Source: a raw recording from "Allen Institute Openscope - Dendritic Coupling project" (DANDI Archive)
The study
The authors image awake, head-fixed mice, free to run on a wheel, at two depths of visual cortex at once with a dual-beam two-photon mesoscope. Mice are habituated to Gabor-patch sequences and natural movies, whose patterns are violated in later sessions, to test whether coupling between apical dendrites and cell bodies depends on how well visual input matches predictions.

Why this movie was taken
It is one of many recordings, not chosen for what it shows, from a session without violations. Male mouse 661749 (Cux2-CreERT2;Camk2a-tTA;Ai93, 100 days old), posteromedial visual area; layer 2/3 pyramidal neurons express GCaMP6f (brighter when calcium rises with activity). Left: nominal depth 65 µm, aimed at apical dendrites, possibly with upper somata. Right: 155 µm, aimed at cell bodies. A bright cell can ghost at the same spot in the other panel. Blank screen 0–9.8 s, then 'fixed' Gabor sequences to 50.1 s: four 0.3 s images and 0.3 s blank, every 1.5 s. Recorded running speed is 0 throughout. 160 frames, about 0.32 s apart, each averaging three raw frames (9.5 Hz), so brief events are blurred. Motion-corrected and denoised by the authors; contrast fixed but separate per panel, gamma 0.7. Scale not recorded; orientation may be rotated or mirrored.

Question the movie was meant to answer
How does calcium activity behave at each depth during blank screen and regular Gabor sequences, and how are the two depths related?

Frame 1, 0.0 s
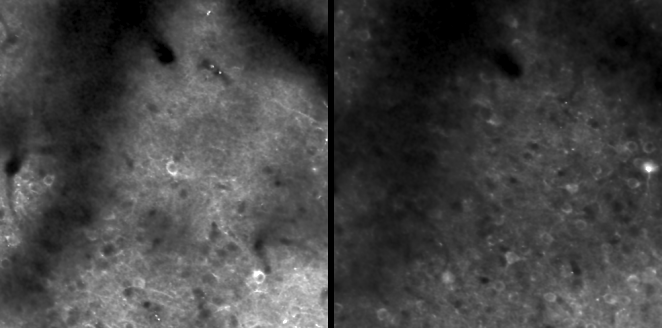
In this patch of posteromedial visual cortex, layer 2/3 pyramidal neurons send apical dendrites toward the pia, where many feedback axons end, while their somata and basal dendrites receive much of the local and feedforward drive. Spikes open voltage-gated calcium channels, and GCaMP6f reports the calcium rise; dendrites can also gain calcium through NMDA receptors and local spikes. The experiment asks whether these compartments stay coupled as visual input becomes predictable, here with an unviolated Gabor sequence.

The mouse is stationary before a blank screen, so any activity now is spontaneous or reflects behavioural state. At the shallow depth, fine neuropil dominates, with thin processes and a few ring-shaped somata, so this plane is not purely dendritic. The deeper plane holds many somata, mostly dim rings because GCaMP is largely kept out of the nucleus. One deep cell with a process is far brighter; it may be active, or simply high in expression or resting calcium, which one frame cannot separate. A spot at the matching place in the shallow plane could be its ghost. Broad dark bands are probably shadows of pial vessels, which hide activity there. Most of the visible population appears near baseline, though that needs later frames to confirm.

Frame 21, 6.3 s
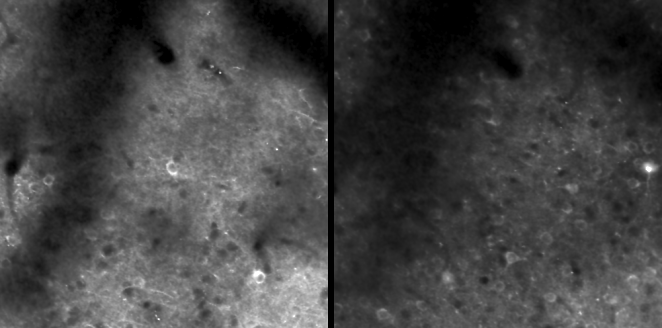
With the screen still blank and the mouse stationary, individual neurons show spontaneous calcium events while most of the network stays quiet. The clearest dendritic one is beside the shallow vessel shadow. A short stretch brightens at 0.9 s and is dim again by 2.2 s. At 5.4 s a much longer length lights up, with side branches and a separate process nearby, and by 6.3 s it is almost back to baseline. Such a fast fall fits GCaMP6f reporting a brief calcium influx.

The extended event probably reflects a burst of back-propagating spikes or a dendritic spike, and the shorter one perhaps a weaker or more local influx. The strongest deep event belongs to another cell: a dim ring soma flares by almost 80% at 4.4 s and is falling by 5.0 s, probably after a few spikes. No deep soma brightens obviously in parallel with the long dendrite, but its parent cell may lie outside the field, so this does not show uncoupling. One shallow soma also brightens modestly, peaking at 4.4 s, then fades. The brightest deep cell hardly changes, favouring high expression or resting calcium over a passing transient.

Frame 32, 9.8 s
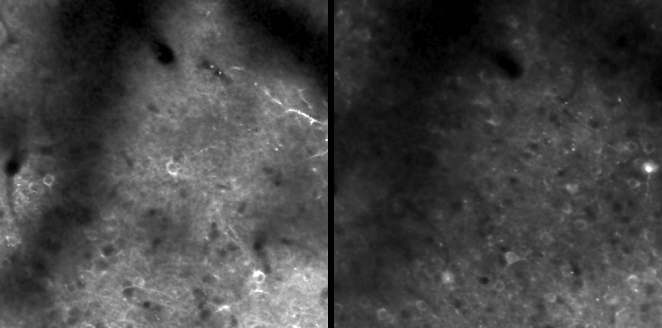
Separate groups of dendrites are still firing at different times, and one event now hints at a link between depths. At 7.6 s two shallow stretches beside the vessel shadow brighten together, then fade over about a second, while the long dendrite seen earlier stays dim. They could be branches of one neuron sharing a back-propagated burst. A small deep spot flashes and decays in step with them. Because it is offset from the hooked shallow stretch, a simple ghost is less likely, and it may be their trunk in cross-section, though no connection is visible. A short deep process above a quiet ring soma flashes at the same moment, so it may belong to this group too. A shallow soma across the field also brightens at 7.6 s and fades by 8.2 s.

By 9.8 s the long dendrite has lit up again, along with a neighbouring process, without an obvious deep partner. The first Gabor is due in this same frame, so timing alone cannot exclude a visual response, but the same branch fired at 5.4 s during the blank. Processes near the lower shallow soma were already brighter at 9.1 s, and the shallow neuropil as a whole begins a faint rise then, before any Gabor.

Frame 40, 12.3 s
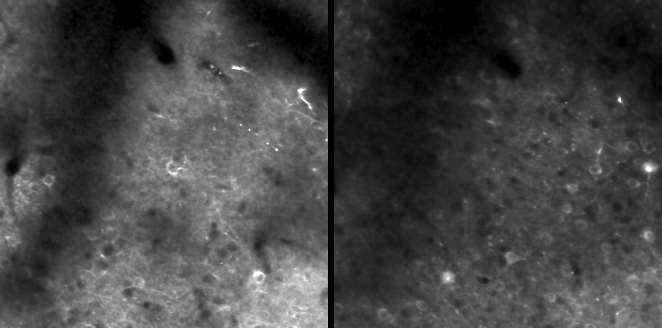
As the Gabor sequences begin, a broad, modest calcium rise passes through both depths, while strong firing stays confined to a few cells. The rise starts by about 9.1 s, before the first Gabor, peaks at 10.1–10.7 s with many shallow puncta and thin processes briefly brighter, and subsides by 11.7 s, then returns by 12.3 s. It is somewhat larger than two similar swells in the blank. Because it leads the onset, a change in arousal or spontaneous network state is at least as likely as a visual response, though the Gabors may have added to it. The long shallow dendrite is still bright at 10.1 s and back near baseline by 10.7 s.

At depth, a soma below the persistently bright cell, silent in the blank, is active at 10.1 s, flares at 11.0–11.3 s and has fallen to about a third of that rise by 12.3 s. That could be visual, but one event cannot separate it from spontaneous firing.

The two shallow stretches that fired together at 7.6 s do so again: a small shared rise at 11.0 s, then a stronger one by 12.3 s, with the small deep spot and the deep process above the ring soma joining in. This repeat strengthens the idea of one neuron sharing back-propagated spikes, though correlated inputs to separate cells remain possible. Since the group also fired in the blank, it does not need Gabors. A deep soma farther away, filled rather than ring-shaped, also starts to brighten at 12.3 s.

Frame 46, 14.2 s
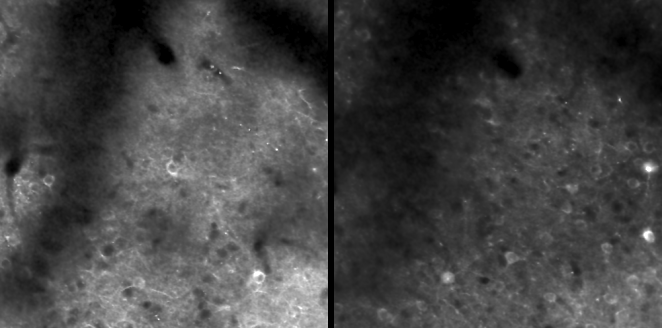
Individual neurons keep firing on their own schedules, and the suspected cross-depth group completes a second shared event. The two shallow stretches stay bright to about 12.9 s, then fade almost to baseline by 14.2 s, with the small deep spot declining alongside. A straight row of shallow puncta and the short deep process above a ring soma rise and fall with them, so this neuron may include more than two branches.

That deep process is already bright at 12.3 s while the ring soma beneath it is faint; both peak at 12.6 s and are much dimmer by 13.2 s. They look attached, but the process also flashed with the cross-depth group at 7.6 s while this soma stayed dark. It therefore probably belongs to the group and only passes close to the soma, and the overlap is not evidence of coupling.

The filled deep soma fires a short burst, peaking at 12.6 s, late in the second sequence, and decays through 14.2 s. The soma below the persistently bright cell flares again from 13.6 s and stays bright at 14.2 s; its flares fall late in the first and third sequences, so visual tuning remains uncertain. Shallow processes around the lower shallow soma peak at 12.9 s and are nearly gone by 13.6 s, and a compact deep spot, offset from them, rises and falls in step. This could be a second neuron spanning both planes.

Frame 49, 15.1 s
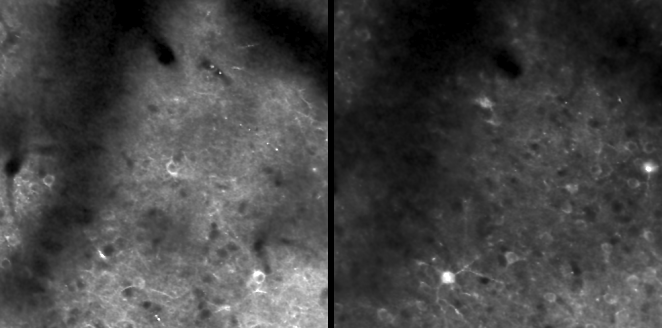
One deep neuron now fires strongly enough to light its soma and basal dendrites together. Its filled soma was still settling from the weaker burst at 12.6 s until 14.8 s; by 15.1 s it is very bright and several thin branches radiate from it. A burst of spikes, back-propagating into the dendrites, would explain this, although the 0.32 s frames hide where it began.

A short shallow process, offset a little from the soma's lateral position, lights in the same frame, so it could be part of the same cell's apical tree. No trunk joins them. A small deep spot near the soma lights with the shallow process; it is far too bright to be a ghost, which carries about a tenth or less of the source signal, so it is probably a real dendrite of this cell.

The soma below the persistently bright cell decays by 14.8 s, ending its second flare. The shallow processes around the lower shallow soma and their compact deep partner fire together again at 14.8 s, a repeat that favours one neuron spanning both planes. Another deep soma, next to the large shadow, brightens from 14.8 s. These events fall within the fourth sequence, but activity remains sparse, and one strong burst cannot establish a visual response.

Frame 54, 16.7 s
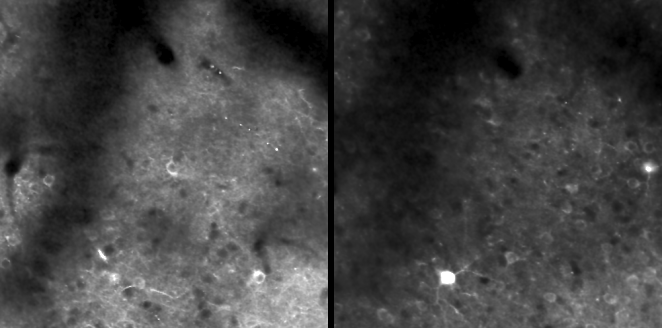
The deep neuron that fired at 15.1 s has probably fired a second burst. Its basal dendrites brighten further to 15.4 s, drop steeply by 15.8 s, stay low to 16.4 s and partly brighten again by 16.7 s. Its soma stays at the display ceiling throughout, so any dip there is hidden. Thin dendrites have more membrane per volume and should clear calcium faster, which may be why they separate the bursts.

The short shallow process dims by 15.8–16.1 s and rebrightens at 16.4–16.7 s, nearly in step with the basal dendrites. This repeat strengthens the idea that it belongs to the same cell's apical tree. A shallow glow directly above the soma is probably its ghost; it also dips and returns, which suggests that the soma's calcium did the same above the ceiling. The shallow process is offset from this glow and brighter than any deep signal at its own position, so it is not a ghost.

The dendritic rises are about one 1.5 s cycle apart, both mid to late in a sequence, as was the weaker burst at 12.3–12.6 s. That could be visual drive, though the cell showed no burst in the first and third sequences. The deep soma beside the shadow fades from 15.4 s.

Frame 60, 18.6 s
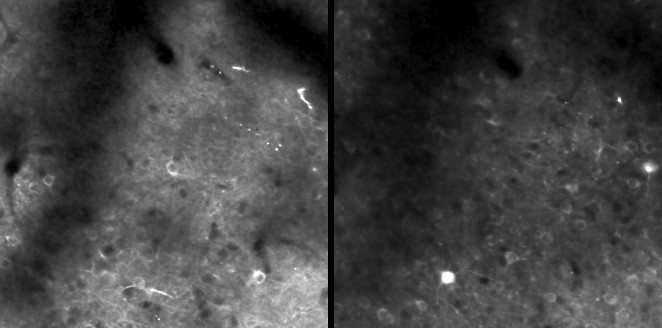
The deep neuron's second burst is ending, and calcium clears from its thin branches before its soma. The basal dendrites and the short shallow process both dim steeply by 17.3 s, a third parallel change that supports one cell. The soma only slips below the display ceiling around 17.7–18.0 s, as expected from its smaller membrane area per volume. It recovers slightly at 18.3 s, with a faint flicker in the shallow process, possibly from a few more spikes. A neighbouring deep soma brightens weakly at 17.0–17.3 s and fades by 17.7 s.

The suspected cross-depth group then fires a third time: both shallow stretches and the small deep spot rise together at 18.3 s and are brighter still at 18.6 s. Repeated co-activation strengthens the case for one neuron sharing back-propagated spikes, though not proof. This event, like that at 12.3 s, comes late in a sequence, but the group was not reactivated in sequences three to five, so it is not locked to every Gabor cycle.

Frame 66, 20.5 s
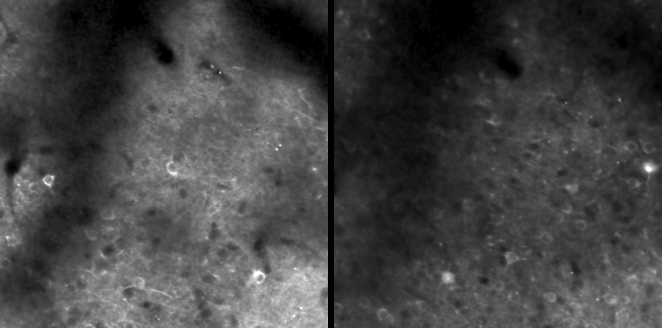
The cells that fired together around 18.6 s are now clearing their calcium, and a different neuron takes over. Both shallow stretches of the suspected cross-depth group stay bright to 18.9 s, drop by 19.2 s and are near baseline by 19.9 s, with the small deep spot declining a little more slowly, as a thicker trunk might. This third shared decay supports a common spike source. A shallow row of puncta fades with them, as it did after 12.6 s; the beads could be boutons of the same neuron's axon or a dendrite weaving through the plane. A process near the lower shallow soma also fades, so other cells may have been co-active.

The strongly firing deep neuron keeps clearing calcium: its soma pauses at a moderate brightness around 19.5 s and is dimmer again by 20.5 s, and its faint basal dendrites vanish by 19.2 s.

Two other deep somata, one within the vessel shadow, brighten briefly at 18.9 s. A shallow soma beyond the shadow then rises from 19.9 s and is bright by 20.5 s, with no clear deep partner. It began late in the seventh sequence, but handover between sparse cells does not establish visual drive.

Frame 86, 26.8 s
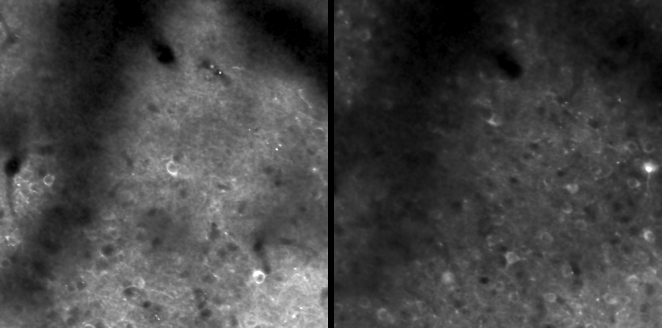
The suspected cross-depth group fires a fourth time, now its strongest event in this stretch. Both shallow stretches are near baseline at 22.7 s, intensely bright at 23.6–24.3 s and near baseline again by 25.8 s. The small deep spot follows the same course, as expected if shared back-propagated spikes fill one neuron's trunk and branches. The row of shallow puncta rises with them once more and has largely faded by 24.6 s, while the stretches stay bright. Boutons on the same neuron's axon, which often clear calcium quickly, would behave this way; a correlated partner is the alternative.

The soma below the persistently bright cell flares again at 23.6 s, fades, and rises once more by 26.8 s. These rises fall early to mid-sequence, unlike its first flares, which weakens the case for a fixed visual phase. Another deep soma brightens at 25.8 s and is fading by 26.8 s.

The shallow soma beyond the shadow is dim by 21.4 s, and the strongly firing deep soma sinks towards baseline.

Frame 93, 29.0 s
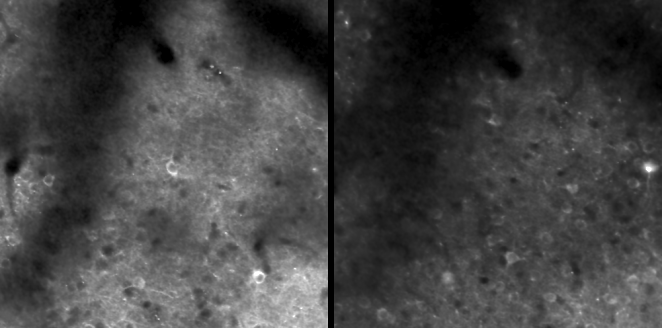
The deep soma below the persistently bright cell completes another short spike burst while most of the network stays quiet. It climbs from 26.8 s, peaks at 27.1–27.4 s, is still raised at 27.7 s and is a dim ring by 28.4 s. Calcium clearance in under about a second fits a few spikes reported by GCaMP6f, with little sustained firing. This peak falls mid-sequence, whereas earlier ones came early or late, so the cell looks less tied to one Gabor phase. No clear shallow partner lights up, but its apical branches may lie outside the plane.

Two shallow puncta bright at 26.8–27.1 s fade by 27.7 s. A deep punctum nearby peaks at 27.1 s and fades with them, but its offset argues against a simple ghost and one overlap cannot show a shared neuron; they could be boutons or dendrite crossings. A deep triangular soma brightens modestly around 27.4–27.7 s, and a small spot across the vessel shadow brightens at 29.0 s, again on separate schedules.

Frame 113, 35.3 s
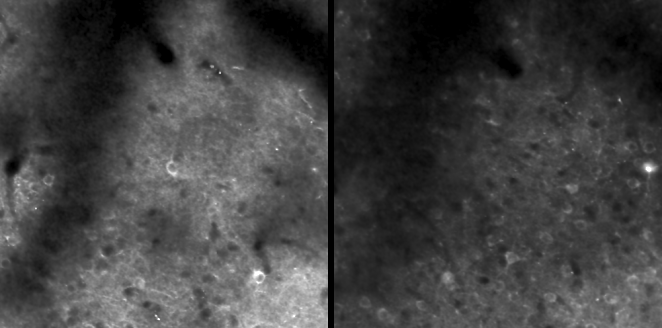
The suspected cross-depth neuron fires a fifth time, and this event has a second burst. Both shallow stretches and the small deep spot are near baseline at 31.2 s and very bright together at 32.2 s. They dim by 33.1 s, rebrighten to a peak at 34.1 s and fade again by 35.3 s. Tracking both the strong rise and the smaller one favours shared back-propagated spikes in one trunk and its branches. The first rise begins late in a sequence and the second early in one, so no Gabor phase is fixed.

The shallow row of puncta also lights at 32.2 s, mostly dims by 33.1 s and rises about as much again at 34.1 s. Having joined this group in every strong event, it could be boutons on the same neuron's axon, or a correlated partner.

The processes around the lower shallow soma and their compact deep partner fire together again at 31.8 s and are nearly dim by 32.5 s, after about 17 s of silence. The shared silence as well as the shared flash favours one neuron reaching both planes. The deep spot across the vessel shadow has faded by 31.2 s, and most deep somata stay quiet.

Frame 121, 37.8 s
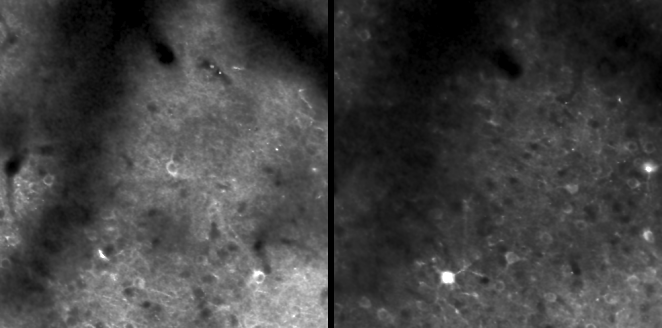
The deep neuron that burst at 15.1 s fires strongly again, and its putative apical process joins it. The soma is a modest disc through 37.5 s. By 37.8 s it is very bright, with several basal dendrites radiating from it, and the short shallow process has lit in the same frame. This renewed coincidence after a long gap favours a single cell whose spikes back-propagate both ways, although 0.32 s frames hide where the burst began. As before, the rise falls late in a Gabor sequence. That is compatible with unreliable visual drive, but four bursts, one of them weak, among many silent sequences cannot establish tuning.

Before this, the suspected cross-depth neuron fires a sixth time. Its shallow stretches start rising at 36.6 s, peak with the deep spot at 36.9 s and are nearly dim by 37.8 s. This onset falls around the inter-sequence blank, again arguing against a fixed phase. A separate deep soma more than doubles its brightness at 35.9 s and fades within a second, and the soma below the persistently bright cell climbs further from 37.5 s.

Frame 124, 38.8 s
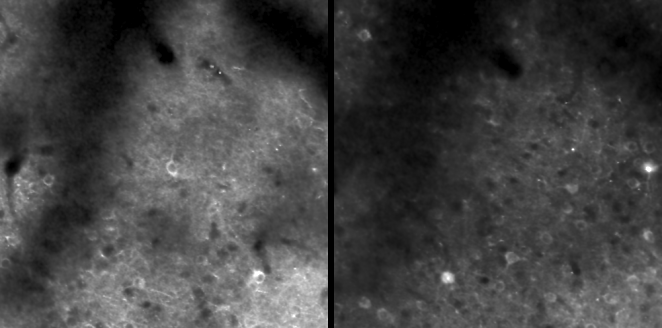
The deep neuron's renewed burst ends quickly, with its compartments clearing in the same order as before. Its soma, basal dendrites and the short shallow process all remain bright at 38.1 s. By 38.5 s the basal branches have almost vanished and the process is nearly dim, while the soma is only starting to fall; it is much dimmer by 38.8 s. This fourth parallel fall favours one cell, with calcium leaving its thin branches sooner. The soma comes down far faster than after 15.1 s, which supports the earlier plateau having needed a second burst.

The soma below the persistently bright cell also peaks at 38.1 s and has lost about half of that rise by 38.8 s. The processes around the lower shallow soma light at 38.1 s, strengthen at 38.5 s and are nearly gone by 38.8 s, and their compact deep partner does the same, so this candidate cross-depth neuron has fired again. The lower shallow soma barely changes, so it is not the parent cell. The rise begins around the inter-sequence blank. A deep soma across the vessel shadow and a separate deep punctum brighten by 38.8 s, so activity stays sparse and staggered.

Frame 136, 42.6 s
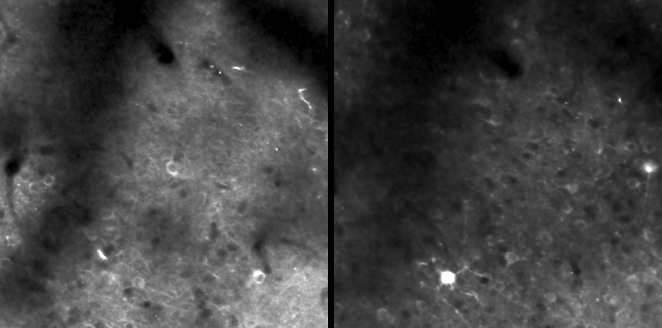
The strongly firing deep neuron bursts again, and its putative apical process joins it once more. The soma has settled to a dim disc by 41.9 s; soma and process start to rise together at 42.3 s, and by 42.6 s the soma is at the display ceiling, with basal dendrites radiating from it and the short shallow process very bright. The process stays dark while the soma is quiet, which supports one cell coupled by back-propagating spikes. The rise falls mid to late in a Gabor sequence, as before, but most sequences pass without a burst.

The suspected cross-depth neuron fires twice: both shallow stretches and the deep spot are up at 41.3 s, down by 41.9 s and bright again at 42.6 s. The last event overlaps the deep neuron's burst, perhaps from shared input, though chance could explain it.

The soma below the persistently bright cell gives a strong, short flare at 39.7 s, more than doubling its brightness, as another deep soma rises at 39.7–40.0 s. At 40.7 s the processes around the lower shallow soma and their compact deep partner fire together for the fourth clear time since the Gabors began, then fade by 41.3 s. Repeated co-activation at one lateral offset makes a single neuron spanning both planes likely, although nothing visible joins the parts. A neighbouring deep ring soma brightens at 40.7 s as well, which could be chance.

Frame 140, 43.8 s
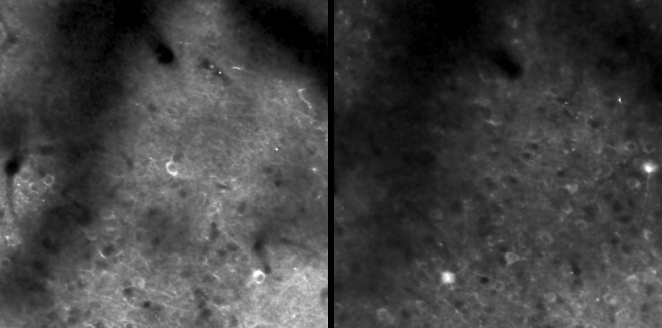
The deep neuron's burst has ended, and its compartments again clear calcium in sequence. Its basal dendrites are already weaker at 42.9 s and almost gone by 43.2 s, and the short shallow process dims with them. The soma stays near the display ceiling until about 43.2 s, then falls through 43.8 s. This repeated order fits faster clearance in thin branches, and there is no sign here of the second burst that followed the one at 15.1 s.

The suspected cross-depth neuron keeps a different schedule. Its hooked shallow stretch is brighter at 42.9 s, while the other cell's dendrites are already fading. Both stretches have lost most of their signal by 43.8 s, but the deep spot still keeps over 40% of its peak rise, as a thicker trunk with less membrane per volume might. The overlap at 42.6 s therefore looks like two separately timed bursts, although shared input remains possible.

The soma below the persistently bright cell flares briefly around 43.2 s, early in the new sequence, and is dimmer by 43.5 s, probably after only a few spikes.

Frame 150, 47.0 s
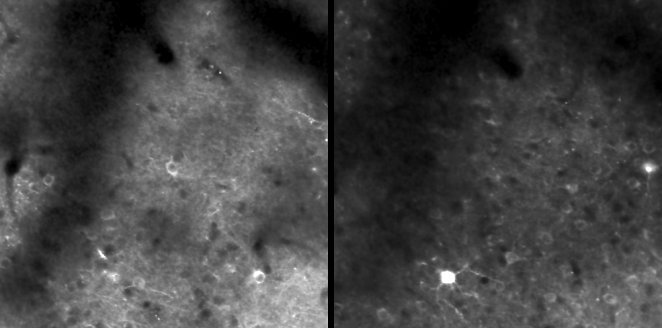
The strongly firing deep neuron spends about three seconds recovering, then fires another large burst. Its soma sinks to a dim disc by 45.4–46.3 s, as expected when calcium pumps clear the last of the 42.6 s event with little new spiking. From 46.7 s the soma is at or near the display ceiling and its basal dendrites are lit. The short shallow process, dark at 46.3 s, lights with them for a fifth clear time, and its silence in between further supports one cell coupled by back-propagating spikes. The adjacent glow directly above the soma is probably its ghost.

Every burst of this neuron, including the weak one at 12.6 s, has begun mid to late in a Gabor sequence. That hints at unreliable visual drive late in the pattern, but many sequences passed without a burst.

The suspected cross-depth neuron stays quiet, with both stretches and the deep spot dim at 47.0 s. Part of the long shallow dendrite that fired at 5.4 and 10.1 s begins to light then, so several neurons may be co-active. Otherwise, a deep punctum flickers at 44.4–44.8 s.

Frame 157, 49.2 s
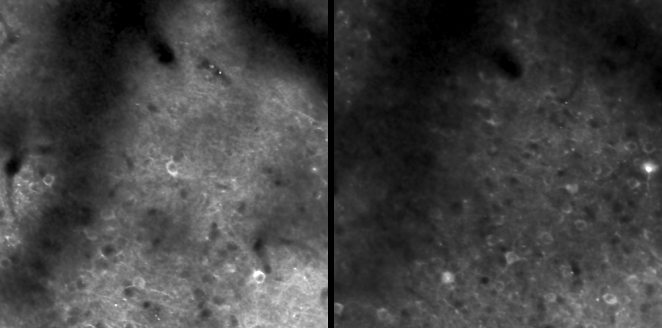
The deep neuron's burst is over, and calcium leaves its compartments in the same order as before. Its basal dendrites are almost gone by 47.3 s, and the short shallow process falls with them, while the soma stays at the display ceiling. The soma drops from 47.6 s and is a modest disc by 49.2 s. That order fits thin branches of the same cell clearing sooner, although the ceiling delays the apparent fall of the soma. No second burst follows, and the cell stays silent through the next full Gabor sequence.

Other neurons take over one after another. The long shallow dendrite peaks at 47.3 s, near a sequence boundary, and is dim by 47.9 s; this is its first clear event since 10.1 s. A small shallow patch beside the lower shallow soma peaks at 47.6 s and has faded by 48.5 s. A deep soma at the field edge roughly triples its brightness at 47.6–47.9 s and is much dimmer by 48.5 s, probably after a short spike burst. At 48.2–48.5 s the processes around the lower shallow soma fire weakly, with only a faint change in their deep partner. By 49.2 s the shallow plane is quiet and only one lower deep soma and a spot beside it are still raised; the Gabors continue without a population response locked to each cycle.

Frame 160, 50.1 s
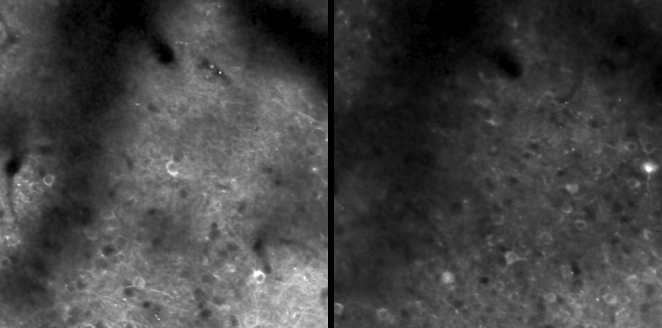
The network ends this stretch with sparse, weak activity, most neurons clearing calcium. The strongly firing deep soma slips a little lower from 49.2 s to 50.1 s, and its basal dendrites and short shallow process stay dark. It therefore skips the mid-to-late part of another Gabor sequence, so any visual drive would have to be unreliable. The suspected cross-depth neuron is also quiet in both planes.

The lower deep soma and the spot beside it fade from 49.5 s, probably after a few spikes. The deep soma at the field edge fires again at 49.5 s, less strongly than at 47.9 s, and is falling by 49.8 s. A shallow row of puncta near the upper vessel becomes faintly brighter by 50.1 s, perhaps boutons or a beaded dendrite, with no clear deep partner.

Across the recording, sparse, staggered firing is the main pattern. A broad, modest rise straddled the first Gabors but began before them, and no population response followed each cycle. Repeated shared events suggest cross-depth coupling in three putative neurons, but no trunk was traced.

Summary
Layer 2/3 pyramidal neurons spike sparsely, and GCaMP6f reports the calcium entering their somata and dendrites. While the stationary mouse viewed a blank screen, dendrites and a few somata already fired at separate times, including a long shallow dendrite at 5.4 s. A broad, modest rise in both planes began at about 9.1 s, straddled Gabor onset and peaked at 10.1–10.7 s. Activity stayed highest until about 19 s, then became sparser. Two shallow dendritic stretches and a small deep spot brightened together at 7.6, 12.6, 18.6, 24.0, 32.2, 34.1, 36.9, 41.3 and 42.9 s, probably as one neuron's trunk and branches. A filled deep neuron burst weakly at 12.6 s and strongly from 15.1, 16.4, 37.8, 42.3 and 46.7 s; each strong burst lit its soma, basal dendrites and a short shallow process, probably part of its apical tree. A third set, shallow processes around one shallow soma and a compact deep spot, fired at 12.9, 14.8, 31.8, 38.5 and 40.7 s. Back-propagating spikes would explain this joint activity. After strong bursts, calcium fell within about a second in thin branches and more slowly in the soma. By 50.1 s most cells were near baseline.

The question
The movie answers this partly. Activity at both depths is sparse, brief and mostly asynchronous, during the blank as well as the Gabors. Events were somewhat more frequent during the Gabors in a rough count, but 9.8 s of blank is too short for a fair comparison. The onset rise began before the first Gabor and similar, smaller swells occurred in the blank, so a visual response is neither shown nor excluded; averaging over all cycles reveals no population response locked to the sequence. The depths appear coupled within three putative neurons. Simple ghosting does not explain the links: the paired signals are laterally offset, and ghosts carry only about a tenth or less of the source signal. No trunk was traced, so correlated neighbours remain possible. Events lacking a partner may belong to cells outside the field, or to branches where back-propagating spikes evoke little calcium, as in some layer 2/3 dendrites in slices (PMC8979587). Without violations, the movie cannot show whether prediction changes coupling.

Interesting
First, all six bursts of the filled deep neuron began 0.6–1.0 s into the 1.5 s cycle, though about 20 of 27 sequences evoked none. Random timing would cluster this tightly about 1% of the time, but I noticed it after the fact and among about a dozen candidate signals. It could be unreliable tuning to a later image. My confidence is low. Testing many repeats against shuffled onset times, then reordering the images, would settle it.

Second, this neuron's soma is brightest at its centre even at rest, whereas most somata are rings. GCaMP may have entered its nucleus; nuclear accumulation has been linked to disturbed calcium signalling (PMC5904127), so its calcium or firing could be atypical. My confidence is low to moderate, since focus could hide a dark nucleus; the persistently bright cell is at the display ceiling and cannot be judged. A z-stack, nuclear staining and targeted recording would test it.

Third, a straight row of shallow puncta and a short deep process follow the first cross-depth group through most of its events, the puncta often fading sooner. The puncta could be boutons of the same neuron's axon and the process another of its branches; the process passes beside a ring soma that fired with it only at 12.6 s. My confidence is moderate that they share a spike source and low for the anatomy. Faster imaging, single-cell stimulation and reconstruction would distinguish these from correlated partners.

